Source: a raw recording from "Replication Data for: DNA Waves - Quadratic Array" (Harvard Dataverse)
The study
Cell-free polymer physics. Solutions of purified, fluorescently stained DNA are driven by pressure through a microfluidic channel holding a square array of fixed micropillars and filmed by widefield fluorescence. DNA length, concentration, buffer and pressure vary between recordings. There are no cells or enzymes, and single molecules are not resolved.

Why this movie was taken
It is one condition of the series: 10 kbp DNA, 422 ng/uL, in 5x TE with beta-mercaptoethanol (inferred 3%), nominal pressure 1500 mbar; when pressure was switched on or off is unknown. Grey is DNA-bound dye (YOYO-1 per the paper); brightness roughly follows local DNA amount and illumination. Pillars (about 18 um pitch) and walls are dark. The field is mid-array (inferred from the file name), 10x, about 1.60 um/pixel (inferred). The 225 consecutive raw frames are 21.0 ms apart (exposure 19 ms), 7.11 to 11.83 s into a 19 s recording. Flow direction is not recorded, and fluid can pass several pillars between frames. Contrast is fixed within this movie but not comparable with others. The recording was not selected for its content and may be uneventful.

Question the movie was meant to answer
At this pressure, how is DNA fluorescence distributed among the pillars, and does that distribution change over time or stay the same?

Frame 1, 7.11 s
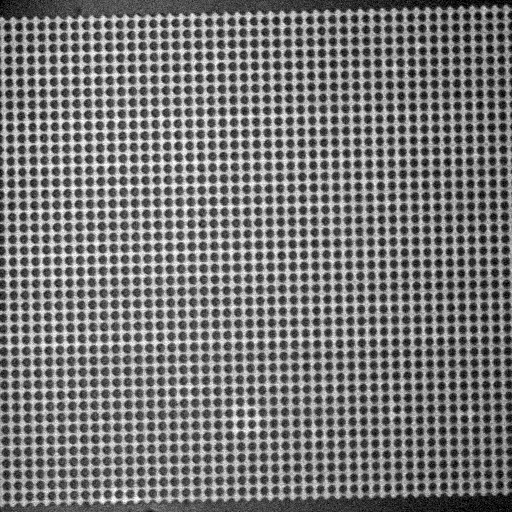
The working material is a solution of 10 kbp DNA, coils with a contour length of about 3.4 µm that are far smaller than the 18 µm pillar pitch. At 422 ng/µL the coils probably overlap, making the solution semidilute and viscoelastic. At rest, thermal motion keeps each chain coiled and the solution well mixed. Under pressure, the liquid accelerates through each gap between pillars and slows behind it, so chains are repeatedly stretched and allowed to recoil. If stretching outpaces relaxation, probably milliseconds for this length, elastic stress can build up. Related studies of longer DNA in pillar arrays report that such stress can organise DNA into moving bands of high and low concentration. The experiment asks whether this happens here at a nominal 1500 mbar.

For now the DNA is spread almost evenly: the spaces between pillars have similar fluorescence across the array, without bands or depleted lanes, and the slow fall toward one side could be illumination. The exceptions are a brighter patch spanning a few pillars in the lower half and a fainter one along the lower wall. These may be local DNA excess, entangled or adsorbed DNA, or dyed debris. One frame cannot show whether they move, or whether the solution is flowing.

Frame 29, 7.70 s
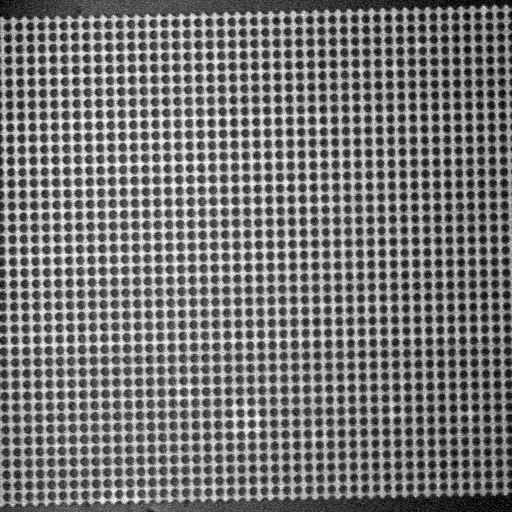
The DNA solution keeps its even distribution over these 0.6 s. The spaces between pillars stay similarly bright, and averaged along the flow each lane holds its fluorescence to within about 2%, so no concentrated band or strongly depleted lane forms or crosses the array. If the chains are being stretched between pillars, the resulting stress is not separating DNA-rich from DNA-poor liquid on a scale visible here.

The solution is probably already flowing. Uniform fluorescence cannot show this, because equally stained solution replaces whatever leaves, but a very faint streak lies along one mid-channel lane at 7.40 s and its continuation, nearer the brighter side of the field, follows in the next exposure. A small dyed aggregate carried at roughly 20 mm/s would leave such a pair; the signal is close to the noise.

The brighter patch stays around the same few pillars, and the fainter one stays at the lower wall, so neither is a travelling DNA wave. In flowing liquid the material is probably held in place, as adsorbed or entangled DNA or stained debris would be.

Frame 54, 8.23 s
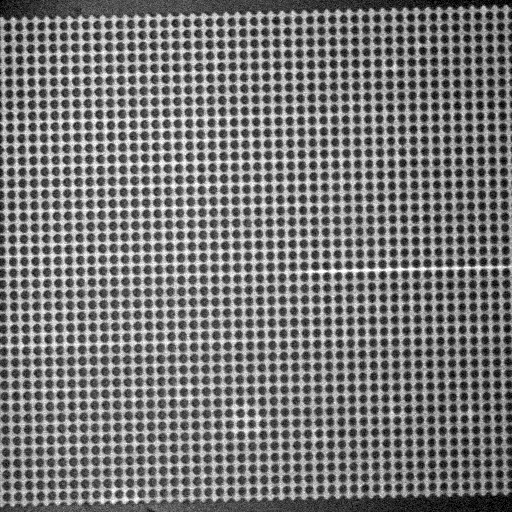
The solution is very probably flowing fast along the pillar rows, now with much clearer evidence than the faint streak at 7.40 s. At 8.23 s a thin bright streak runs straight down one lane, spanning about 19 pillars to the field edge. At about 340 µm it is a hundred times longer than one 10 kbp molecule, so it is probably a dyed aggregate or debris particle smeared by its own motion. If compact, it moved at least about 17 mm/s; a long strand is less likely. One streak by itself gives the flow axis, not its direction.

At that speed, liquid passes a pillar in about a millisecond, so chains may have little time to recoil between gaps. Yet the surrounding DNA stays evenly distributed, with no bands, although each exposure would blur finer variation along the flow. The two bright patches persist, making attached material more likely than free DNA.

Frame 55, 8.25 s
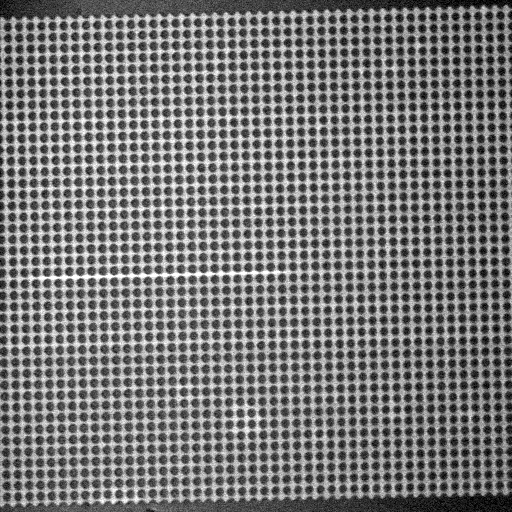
The DNA solution is flowing from the dimmer side of the field toward the brighter side, at about 20 mm/s along this lane. The earlier streak is gone, and one of similar brightness spans about 22 pillars farther along the same lane. The two almost meet; the short gap fits the 2 ms between exposures, so this is very probably one object crossing the field. The match also argues against a long strand: a compact aggregate or debris particle, at most a few tens of micrometres long, explains both streaks.

The particle keeps to its lane past about 40 pillars, so the flow there is straight, without visible sideways swings. Chains in such lanes are probably deformed at around 1,000 per second, fast enough to challenge millisecond relaxation. Even so, the DNA remains evenly distributed, and the particle leaves no enriched or depleted trail. The patch in the lower half stays put, strengthening the case for attached material.

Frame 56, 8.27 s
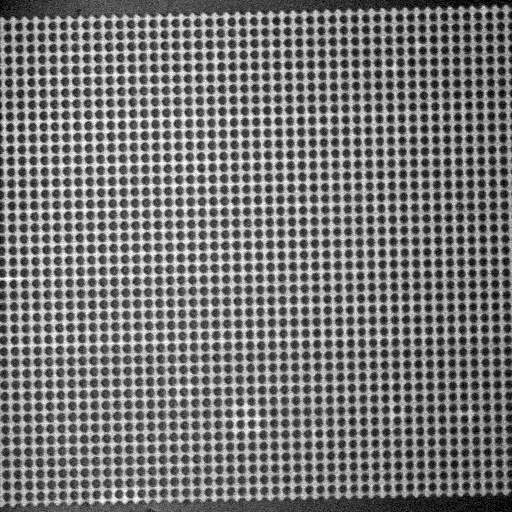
The flowing DNA solution has now carried the bright particle out of the field. Only a short streak remains, spanning about two pillars in the same lane at the downstream edge. It begins just beyond where the last streak ended, as expected if the particle left within the first few milliseconds of this exposure. This third sighting confirms the flow direction and argues for a steady speed of about 20 mm/s in this lane.

Behind the particle, the lane looks like its neighbours again, so the passage left no lasting excess or loss of DNA. At this speed, liquid crosses the whole field in about 40 ms. If flow was similar from the start, the evenly bright solution has been replaced more than twenty times since 7.11 s without a visible band. Chains are probably still being stretched at each gap, but without detectable large-scale sorting. The lower patch remains in place against this flow, as attached material would.

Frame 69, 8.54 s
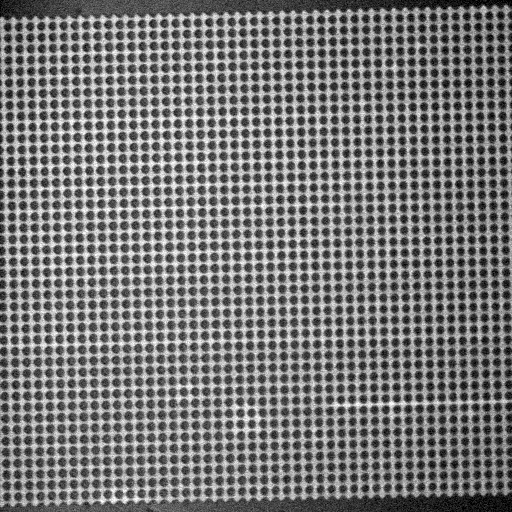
The flowing DNA solution now carries a second bright particle into the field, about a dozen lanes nearer the lower wall than the first. Its motion-smeared streak runs about 16 pillars in from the upstream edge, roughly 290 µm. A compact aggregate or debris particle that entered during this exposure must have moved at least 15 mm/s, compatible with the earlier 20 mm/s. Fast flow along the rows is therefore not peculiar to one lane, and it again looks straight, without visible sideways swings.

Between the two particles, the solution had time to cross the field about six times, yet the DNA between pillars stays evenly bright, with no bands or depleted lanes. Stretching at the gaps is probably continuous, but it is not visibly concentrating DNA. The lower patch has not moved. The new particle's lane leads along the patch's upper edge, so its path there may show whether the patch obstructs flow.

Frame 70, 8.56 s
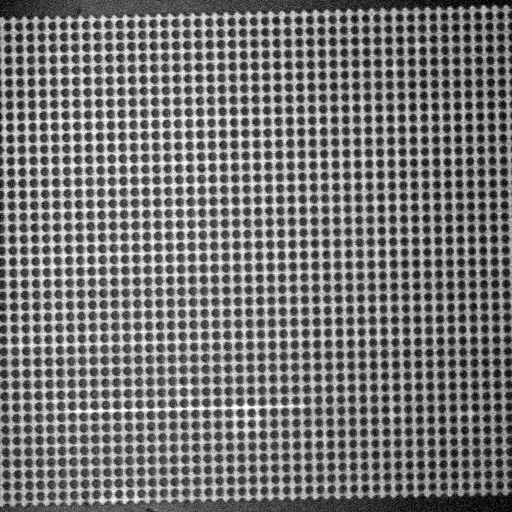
The flowing DNA solution carries the second particle downstream at about 20 mm/s, matching the first lane and suggesting that flow speed is similar across this part of the array. Its new streak spans about 21 pillars in the same lane. The gap before it, between two and three pillars, fits the 2 ms between exposures, so this is very probably the same compact aggregate or debris particle.

The particle passes the upper edge of the stationary patch without leaving its lane and continues about 15 pillars beyond. The patch therefore does not block this lane or visibly divert its flow. Attached material thin enough, or far enough out of the particle's path, for liquid to pass would explain this. The streak is brightest beside the patch, but their light adds there, so brief slowing cannot be judged. Elsewhere the DNA remains evenly distributed, with no band or depleted lane.

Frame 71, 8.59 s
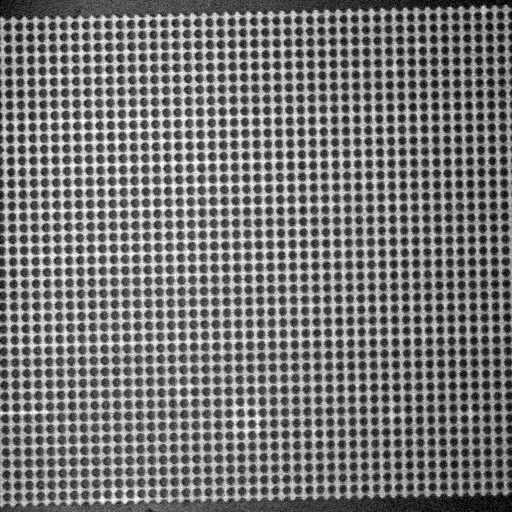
The flowing DNA solution has carried the second particle out of the field, leaving only a streak about four pillars long at the downstream edge of its lane. The gap of about two pillars since the last streak again fits roughly 20 mm/s across the 2 ms between exposures. That resembles the gap before the patch, so the patch caused no large lasting slowdown in this lane, although such short gaps measure speed only coarsely.

The stationary patch looks as it did before the encounter. The particle neither lodged there nor visibly pulled material loose, and the extra brightness at the patch's edge disappeared with the streak, as overlapping light would. This favours firmly held material, probably adsorbed or entangled DNA or stained debris. The emptied lane matches its neighbours, and the array still shows no band or depleted lane. Chains are probably being stretched at every gap, but at this scale the DNA remains evenly mixed.

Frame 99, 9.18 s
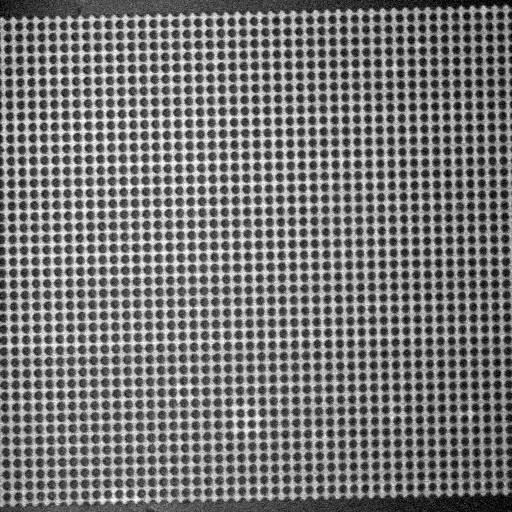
The DNA solution stays evenly distributed over these 0.6 s. Spaces between pillars keep similar fluorescence from lane to lane and along the lanes, and no band or depleted lane forms or crosses the array; small differences come and go like flicker. The solution probably keeps flowing: a very faint streak lies along one lane in the upper half at 8.71 s, and its continuation farther downstream follows in the next exposure, as a small aggregate would leave. No bright particle gives a better measure. At about 20 mm/s, the liquid in view was replaced roughly 14 more times without visible sorting.

This even state therefore looks sustained. One likely reason is chain length: waves are not expected when the DNA is shorter than the spacing between pillar rows (PMC10893274), and these chains are about 3.4 µm long against 18 µm. Rapid relaxation may add to this, but at roughly 1,000 per second of deformation even millisecond relaxation need not keep pace. The patch in the lower half and the fainter one at the wall remain in place with no clear growth or loss, suggesting that little new material is being caught or stripped away.

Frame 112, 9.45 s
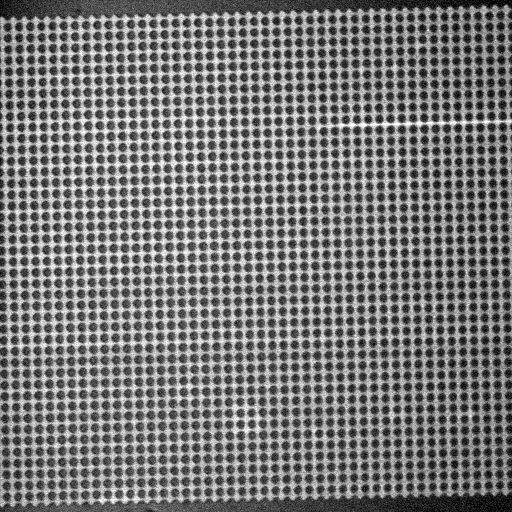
The DNA solution is still flowing fast, now with clearer evidence than the faint streak at 8.71 s gave. A third bright particle, probably a dyed aggregate or debris, leaves a motion-smeared streak running about 16 pillars in from the upstream edge. If it entered during this exposure, it moved at least about 15 mm/s, compatible with the earlier 20 mm/s; this one streak cannot measure speed more closely.

Its lane lies only about ten rows from the upper wall, some 25 rows from the second particle's lane. Fast, straight flow therefore extends across much of the array's width. Sideways swings, which an elastic instability could cause, are not visible along this stretch.

The surrounding DNA remains evenly distributed, without a band or depleted lane, and the attached patches persist. With flow now supported on both sides of the quiet spell, the even state probably reflects continuous replacement by equally stained solution rather than a standstill.

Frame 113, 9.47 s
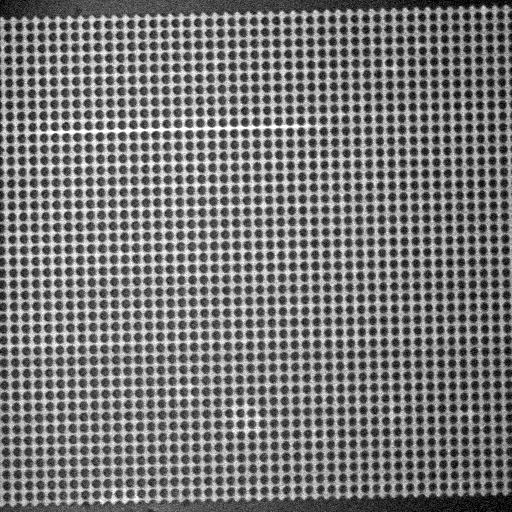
The DNA solution is carrying the third particle downstream at about 20–22 mm/s. Its new streak spans roughly 23 pillars and begins about one or two pillars beyond the previous one, in the same lane. A compact particle moving through the 2 ms between exposures would leave about this gap, so this is very probably one object.

The particle has now followed its lane past about 40 pillars, with no visible sideways swing. Three widely separated lanes have given similar speeds, as expected if drag from the many pillars, rather than the side walls, controls the flow. DNA-rich regions would probably be more viscous and locally slow the liquid, so similar speeds also fit an evenly mixed solution, though particles in three lanes sample little of it.

The upstream lane again matches its neighbours, without a DNA-rich or depleted trail. No band has formed, and the attached patches remain in place.

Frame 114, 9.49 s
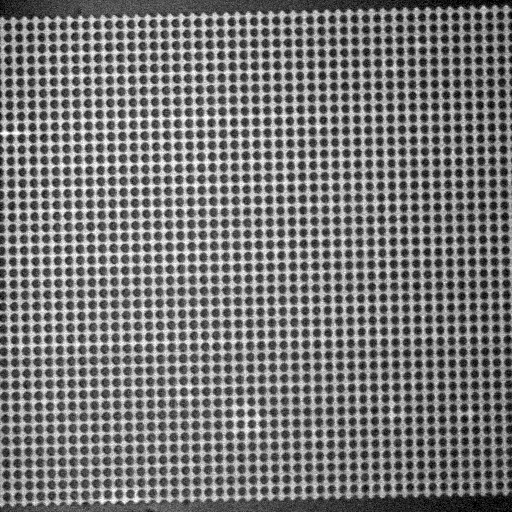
The flowing DNA solution has now carried the third particle almost entirely across the field, leaving only a streak about three pillars long at the downstream edge of its lane. The gap of one or two pillars since the last streak fits the same fast flow across the 2 ms between exposures. All three tracked particles therefore crossed in the same direction at similar speed, pointing to steady, straight flow from 8.23 to 9.49 s, long enough to replace the liquid in view about 30 times.

The lane behind the particle again matches its neighbours, and the attached patch in the lower half remains. The DNA still shows no band or depleted lane. This rules out visible DNA-poor lanes along the flow more firmly than bands across it: a pattern carried at 20 mm/s would smear over about 21 pillars per exposure, so narrow bands moving with the liquid could be hidden, whereas slow or stationary ones should show.

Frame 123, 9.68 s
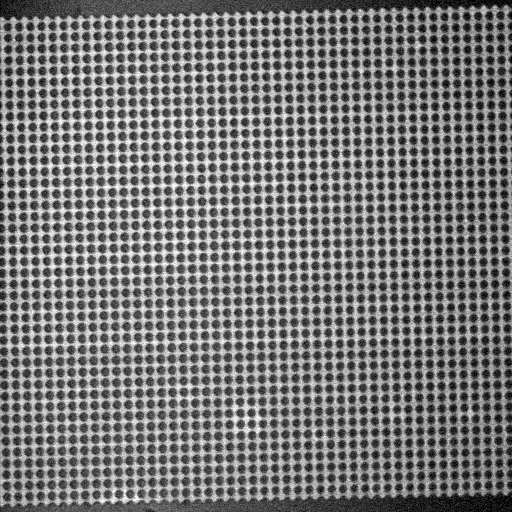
The DNA solution is also flowing fast along the lower side wall, carrying two bright particles past the fainter attached patch. At 9.55 s a streak runs about 12 pillars in from the upstream edge, along the wall. At 9.58 s it has moved on by about 24 pillars and a second streak enters behind it, separated by a short gap. By 9.62 s only the end of the second remains. The gap shows two compact dyed aggregates about 24 pillars apart rather than one strand, each moving at about 20 mm/s. At 9.64–9.66 s another, fainter particle crosses two rows farther in, at about 24 mm/s. Similar speeds beside the wall and mid-channel support drag from the pillars, rather than the side wall, setting the flow.

The DNA is no longer perfectly even. From about 9.61 s the third particle's lane dims by 2–4%, and by 9.68 s the two rows nearest the lower wall are about 2–3% dimmer too. These are weakly DNA-poor lanes, too faint to catch by eye in one exposure; why they follow particle passages is unknown. Both attached patches remain.

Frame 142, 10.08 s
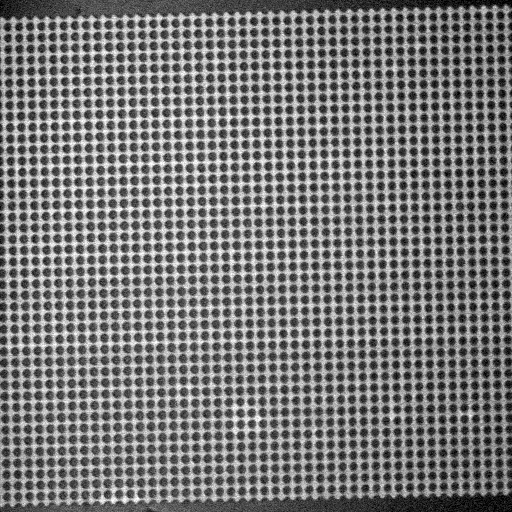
The DNA distribution begins to change, though only by a few percent. The weakly DNA-poor rows along the lower wall and the third particle's lane refill by about 9.8 s. Then, within the upper third of the array, one lane becomes about 2% brighter from 9.9 s, and around 10.02 s a second, six rows farther in, starts to brighten. Neighbours between them stay level or dim by about 1.5%. By 10.08 s these lanes carry roughly 2–3% more fluorescence, while the rest of the array stays even.

The extra signal is drawn out along the flow and confined to single lanes, so it probably marks DNA-richer solution arriving from upstream and staying in its streamlines; with straight flow, little would mix sideways. Whether chain stretching upstream sorted this DNA or it was already unevenly mixed cannot be told here. No bright particle gives the flow speed in this interval. Both attached patches keep their place and approximate brightness, so they are probably neither catching nor shedding much DNA.

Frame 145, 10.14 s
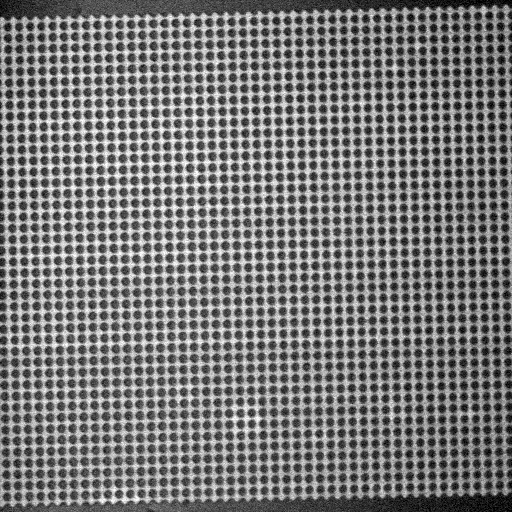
The solution is delivering more DNA into a few lanes of the upper third. Over these 63 ms, four lanes between about the eighth and fifteenth rows from the upper wall become roughly 3–5% brighter than before, while the lanes between them hardly change. The increase is strongest toward the upstream side first and then extends downstream, so the DNA-rich solution is being carried in rather than gathering in place. The rest of the array stays even.

No bright particle tracks the flow, but the incoming DNA-rich lanes show that it continues. Their sharp lane-by-lane alternation means that neighbouring streams exchange little DNA as they pass along the pillars, as straight flow without sideways swings would allow. A sheared or shedding mass of DNA upstream, or poorly mixed solution, could feed some lanes and not others. Both attached patches stay in place.

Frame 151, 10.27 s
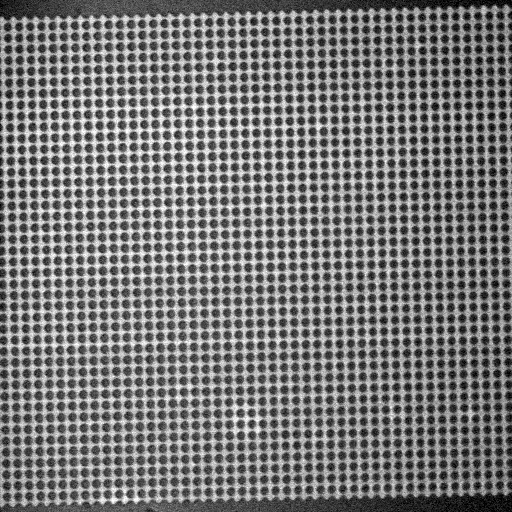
The lane-shaped excess of DNA reaches its peak over these 0.13 s. Five lanes within a strip about 130 µm wide in the upper third are now about 4–7% brighter than before, along the whole field. Lanes between them stay nearly level, and one or two nearer the upper wall, with another toward mid-channel, dim by about 1–3%. Elsewhere the DNA remains even, so this is a local, weak pattern of DNA-rich and DNA-poor lanes, not a wave across the array.

The leading edges crossed the field at very roughly 7 mm/s or more, in some lanes clearly slower than the 20 mm/s particles. That is expected if part of the liquid, close to pillars, floor and roof, moves more slowly than a particle in mid-gap; a slowly advancing concentration front is another possibility. The supply has lasted longer than 0.1 s, several field crossings, so a long stream of richer solution must be arriving. Both attached patches remain without clear fading, so their dye is probably bleaching little on this timescale.

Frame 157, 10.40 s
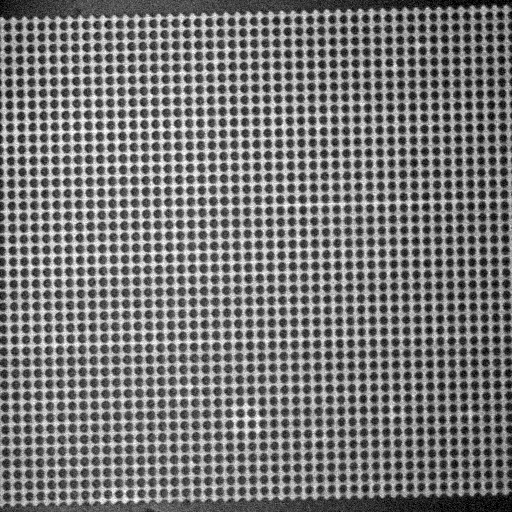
The DNA-rich lanes begin to drain. Their excess falls first at the upstream side, so by 10.40 s it survives mainly in the downstream half, at about 2–4%. The richer supply has evidently ended and ordinary solution is washing through. The trailing edges move at roughly 3–10 mm/s, slower than the particles, as expected if liquid near the pillars and channel faces is replaced last. One lane between the rich ones and one toward mid-channel are about 2% DNA-poor.

The solution still carries fast flow along the rows, marked by a fourth, fainter streak. At 10.40 s it runs straight along one lane in the upper half, a few rows beyond the rich lanes, about 21 pillars in from the upstream edge. If the particle entered during this exposure, its front advanced about 20 mm/s or more. It is probably a smaller or less focused aggregate.

Both attached patches keep their brightness within noise, so the flow is not visibly stripping them. Outside the affected strip, the DNA is still evenly distributed.

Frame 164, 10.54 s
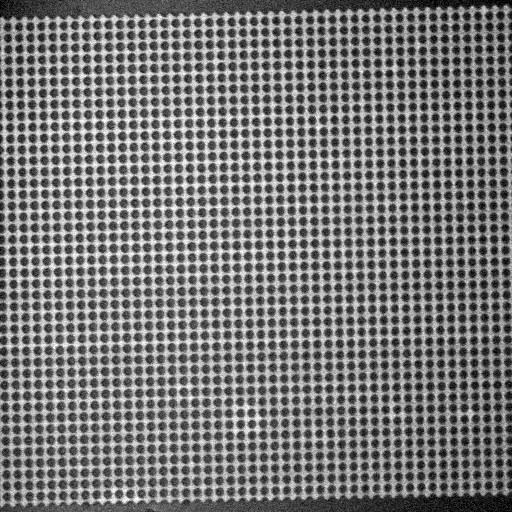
The flowing DNA solution has carried the fourth, fainter particle across the field, which turns the single streak at 10.40 s into a tracked object. At 10.42 s a streak runs about 22 pillars down the same lane, beginning two or three pillars beyond the earlier one and reaching the downstream edge. The short gap fits motion through the 2 ms between exposures, so the flow there is again at least about 20 mm/s. By 10.44 s the lane matches its neighbours.

The DNA-rich lanes empty over the same period. The last clear excess lingers in the downstream half of one lane until about 10.48 s, and by 10.54 s the strip is back within about 1% of its earlier brightness. The whole episode lasted roughly half a second, with the strong phase in any one lane about 0.2–0.4 s. Because it passed through and left no lasting pattern, it fits a parcel of unevenly mixed solution carried downstream better than stress sorting DNA in place, though sorting upstream is not excluded.

Both attached patches remain unchanged within noise.

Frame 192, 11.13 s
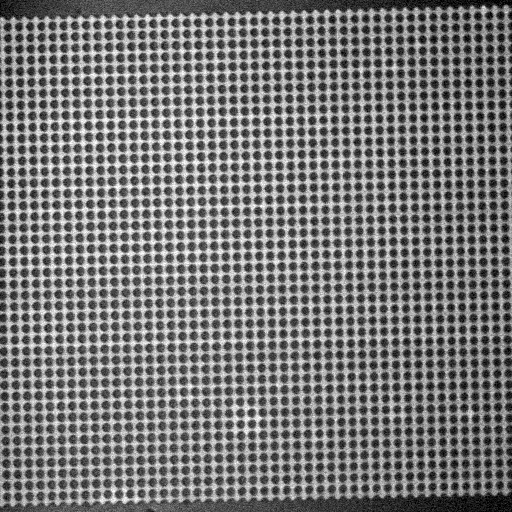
The DNA solution is back to an even distribution over these 0.6 s: spaces between pillars stay similarly fluorescent from wall to wall, and each lane averaged along the flow holds within about 1–2%. The DNA-rich lanes do not return. A very faint streak in one upper lane at 10.80 s, continued downstream in the next exposure, probably marks a small aggregate and suggests that flow goes on. If the earlier 20 mm/s continued, the liquid in view was replaced about 14 times.

Because the field lies mid-array, arriving chains have probably already passed many gaps upstream. Their even spread suggests that repeated deformation does not normally add up to visible sorting. That agrees with the report that DNA shorter than the spacing between pillar rows forms no waves (PMC10893274); fast recoil may contribute but is not measured.

Both attached patches stay in place. The wall patch differs from earlier by no more than about 1%, so it shows no loss of material.

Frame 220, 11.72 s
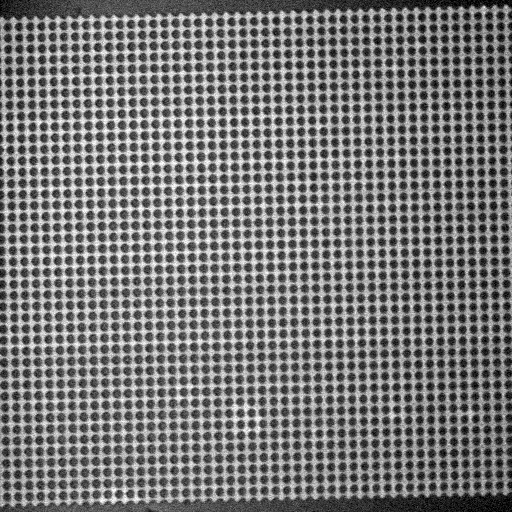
The flowing DNA solution carries a further particle across the field at 11.49–11.54 s, in a lane a few rows on the wall side of the lower-half patch. Its streak first runs about 11 pillars in from the upstream edge, then spans about 26 pillars in the next exposure, then only the last four at the downstream edge. It is probably a dyed aggregate, moving at about 24 mm/s in the same direction as those before. Fast, straight flow therefore persists.

The DNA stays evenly distributed over these 0.6 s: apart from the particle, no lane differs from its earlier brightness by more than about 1–2%, and no DNA-rich lanes like those near 10.2 s reappear. If roughly 20 mm/s held throughout, the liquid in view has been replaced about a hundred times since 7.11 s, nearly always by equally DNA-rich solution. Narrow bands carried with the flow could still be blurred away.

Both patches remain attached, with brightness changes no larger than about noise.

